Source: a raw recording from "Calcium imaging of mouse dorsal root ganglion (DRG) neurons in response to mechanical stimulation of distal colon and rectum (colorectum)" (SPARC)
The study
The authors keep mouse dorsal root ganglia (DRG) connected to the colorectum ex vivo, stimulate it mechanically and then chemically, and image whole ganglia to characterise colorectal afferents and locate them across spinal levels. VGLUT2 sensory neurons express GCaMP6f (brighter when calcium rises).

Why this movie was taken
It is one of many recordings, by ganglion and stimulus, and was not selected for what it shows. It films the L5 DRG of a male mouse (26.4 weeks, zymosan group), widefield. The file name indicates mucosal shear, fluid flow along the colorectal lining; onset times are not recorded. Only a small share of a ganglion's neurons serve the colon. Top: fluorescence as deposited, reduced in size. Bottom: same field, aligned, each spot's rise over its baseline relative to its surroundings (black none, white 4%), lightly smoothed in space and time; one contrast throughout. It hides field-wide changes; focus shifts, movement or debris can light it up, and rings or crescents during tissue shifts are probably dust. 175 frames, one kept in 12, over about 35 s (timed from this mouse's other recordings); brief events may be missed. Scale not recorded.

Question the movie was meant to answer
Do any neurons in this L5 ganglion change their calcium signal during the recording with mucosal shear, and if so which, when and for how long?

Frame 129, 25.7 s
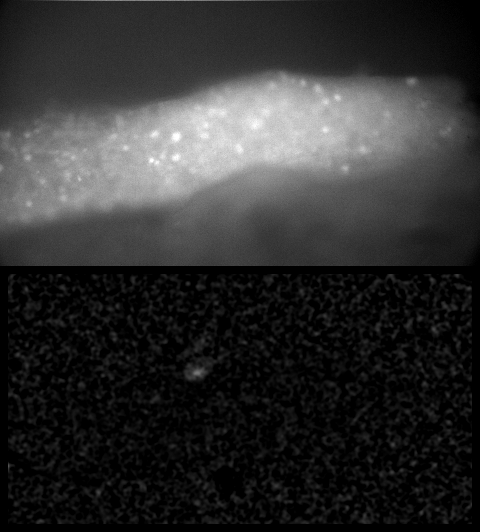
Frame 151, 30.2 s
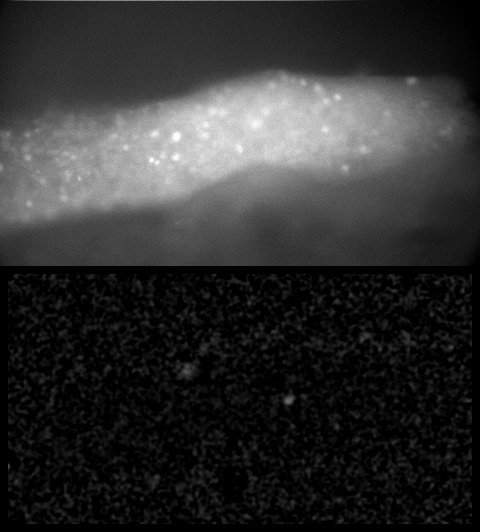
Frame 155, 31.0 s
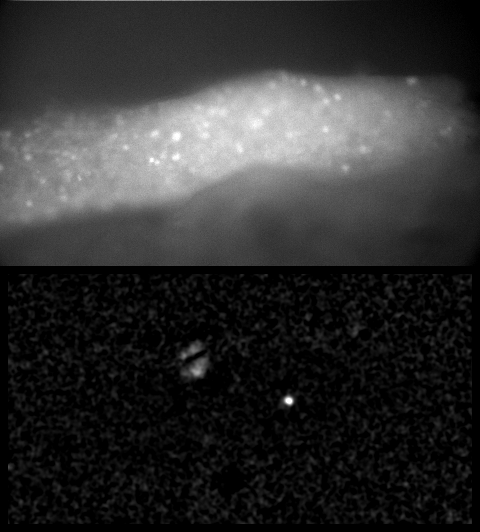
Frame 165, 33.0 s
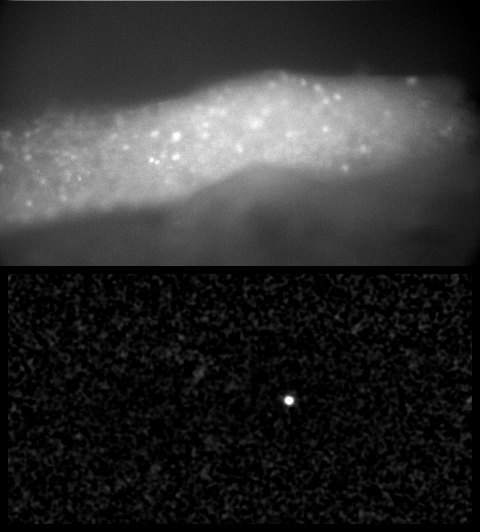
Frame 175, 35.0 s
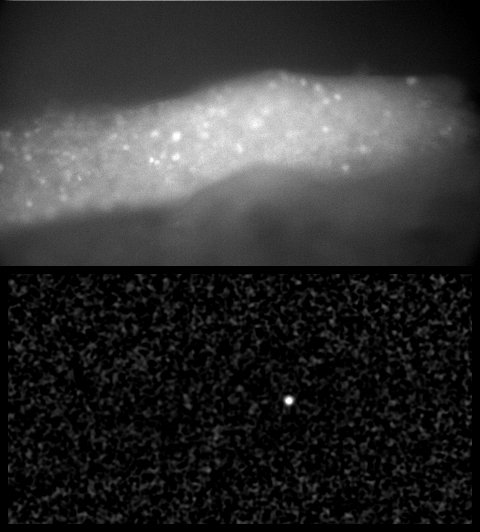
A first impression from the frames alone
One inconspicuous neuron switches from silence to repeated calcium bursts and is still active at the end. A filled, soma-sized spot absent at 30.0 s appears at 30.2 s, jumps at 31.0 s and stays in one place to 35.0 s. My earlier readings of the unsmoothed fluorescence give dips near 31.8, 32.6 and 34.4 s with recoveries after each. GCaMP6f re-brightening before full decay implies new spikes (established knowledge). In my notes this cell was silent in three other recordings of this ganglion, so the burst mode is not its usual state. Candidates (inference) are ectopic or zymosan-promoted soma bursting, an afferent with late activation, or early injury discharge. Cause unknown.

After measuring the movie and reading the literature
A silent sensory neuron starts firing late
In one of four recordings of a mouse sensory ganglion, one nerve cell stayed quiet for 30 seconds and then gave five separate calcium rises, starting about two seconds after the tissue stopped moving and not finished when the recording ended, for an unknown reason.

What is missing comes first: flow times, an unstimulated recording, a naive mouse and full-rate frames. The cause of this activity is therefore untested, and the finding rests on one cell in one of four recordings.

In an L5 ganglion still attached to the colorectum, a neuron that looks like its background stays dark for 30 s and then switches on. In the unsmoothed fluorescence it never exceeds 0.8% before frame 150, then reaches 3.4% at 30.2 s, 9.7% at 31.0 s and 12.4% at 32.2 s. It dips at 31.8, 32.6 and 34.4 s and recovers each time, so the first reader's description holds. Decay between rises takes 1.1-1.5 s. The spot is filled and stable, about 6 px wide; pixels 8 px away do not change and the tissue is nearly still. A focus or movement artefact is very unlikely, and the display panel did not create it, since the deposited image itself brightens from about 204 to 230 grey levels.

Single spikes in this preparation usually give transients above 3-3.5% lasting about 1.3 s. Four of the five rises meet the laboratory's 3% criterion; the one at frame 164 does not. They are compatible with single spikes or brief groups at about 1 Hz (inference). With one frame in twelve kept, 'bursts' cannot be claimed.

Tissue movement is only a rough clock for the stimulus. In both L5 shear recordings it largely stops at frame 142-143, and the cell starts about 1.8 s later, so a response to the end of flow is possible. Against this, it did so in 1 of 2 shear recordings and in neither distension recording, where an injected copy of its first rise was always recovered; weaker events were not tested. A second cell fires late in one distension recording, but small shifts occur beside that firing, so it is weak support.

My best reading, about 50%, is intermittent firing of one sensory neuron with no reliable link to the stimulus; a flow-off response is the main rival, about 25%. Zymosan-promoted or soma-generated bursting, injury discharge and the cell's target are all untested. L5 held 7 of 791 colorectal afferents in an earlier study.

The source paper does not report such firing in the text I read and searched, and used younger mice. The nearest result opened is spontaneous firing of DRG neurons in rat colitis; optical spontaneous activity is also known in inflamed mice. What remains new is a single, clean example. Next steps are full-rate extraction with valve times, longer recordings after flow, and unstimulated controls.

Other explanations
1. Delayed or 'off' response to the end of flow, or to refilling or relaxation of the colon (about 25%). For: movement largely stops at frame 142-143 in both L5 shear trials; cell B fires at frames 166-174, 2.4 s after the large shift at 154 of a distension trial. Against: cell A did this in 1 of 2 shear trials. The movement clock is a proxy chosen after seeing the data: the repeat shear trial has further small shifts at 167-168, and L6 moves until 158. In the distension trial small shifts occur at 167 and 174, beside cell B's firing, so that firing may follow movement and not an 'off' event.
2. Late response to flow that is still running, if movement is a poor clock (about 10%). Against: silence in the repeat shear trial.
3. Neuron of another tissue, driven by something uncontrolled (about 5%). L5 held 7 of 791 colon afferents in a check.
4. Injury discharge after dissection (about 5%); untested.
5. Zymosan-promoted or soma-generated bursting, as the first reader proposed (about 4% as a specific claim); untested: one treated mouse, no naive one, no spike origin.
6. Focus, movement or debris (about 1%). Against: filled stable spot, flat surround, stepwise rise and decay, nearly still field.

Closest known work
Nearest: PMC7811974 (opened by word search): rat colitis, spontaneous activity of DRG C-nociceptors in vivo at 0.11-0.55 Hz, none in normal rats. Same: unprompted firing of single DRG neurons after colonic inflammation. Differs: rat, electrophysiology, sustained for 3 min, colon input confirmed.
PMC11017743 (opened by word search): spontaneous GCaMP6s transients in mouse L4 DRG in inflammatory pain, silenced by lidocaine on the nerve. Differs: in vivo, paw or knee, origin tested.
PMC6513768 (opened in part): same laboratory and method, evoked shear and distension responses, 7 of 791 colon afferents in L5. I found no report of late firing in the parts read.
PMC12140901 (opened by word search): clustered DRG firing after nerve injury linked to vessel motion. Differs: neighbouring cells together, in vivo; here one cell.
PMC3791392 (opened by word search): ongoing calcium transients in spinal afferent endings of stretched mouse colon. Differs: endings, maintained stretch.
Left as new: only this one example, in a mouse ex vivo L5 ganglion.

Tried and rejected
Movement or focus: rejected. Baseline noise: 520 control discs stay at or below 2.02%. Lyr1 and Lyr2 as simultaneous focal planes, suggested by the two-camera paper: rejected, because cell B fires at frames 50-52 in one shear file and at 84, 131 and 141 in the other, and shift traces hardly correlate at zero lag (0.07, 0.20). Missed 3.6% events in the other files: rejected by injection; smaller ones not tested. Population firing: the detector found only cells A and B in the main movie, but it is strict and missed 2 of cell A's own rises; in the distension files it also fires at movement (frames 130, 154), never at cell A. Broad patches near x 175-215, y 80-110 fluctuate while the tissue moves and were not counted. First script failed on a missing module.

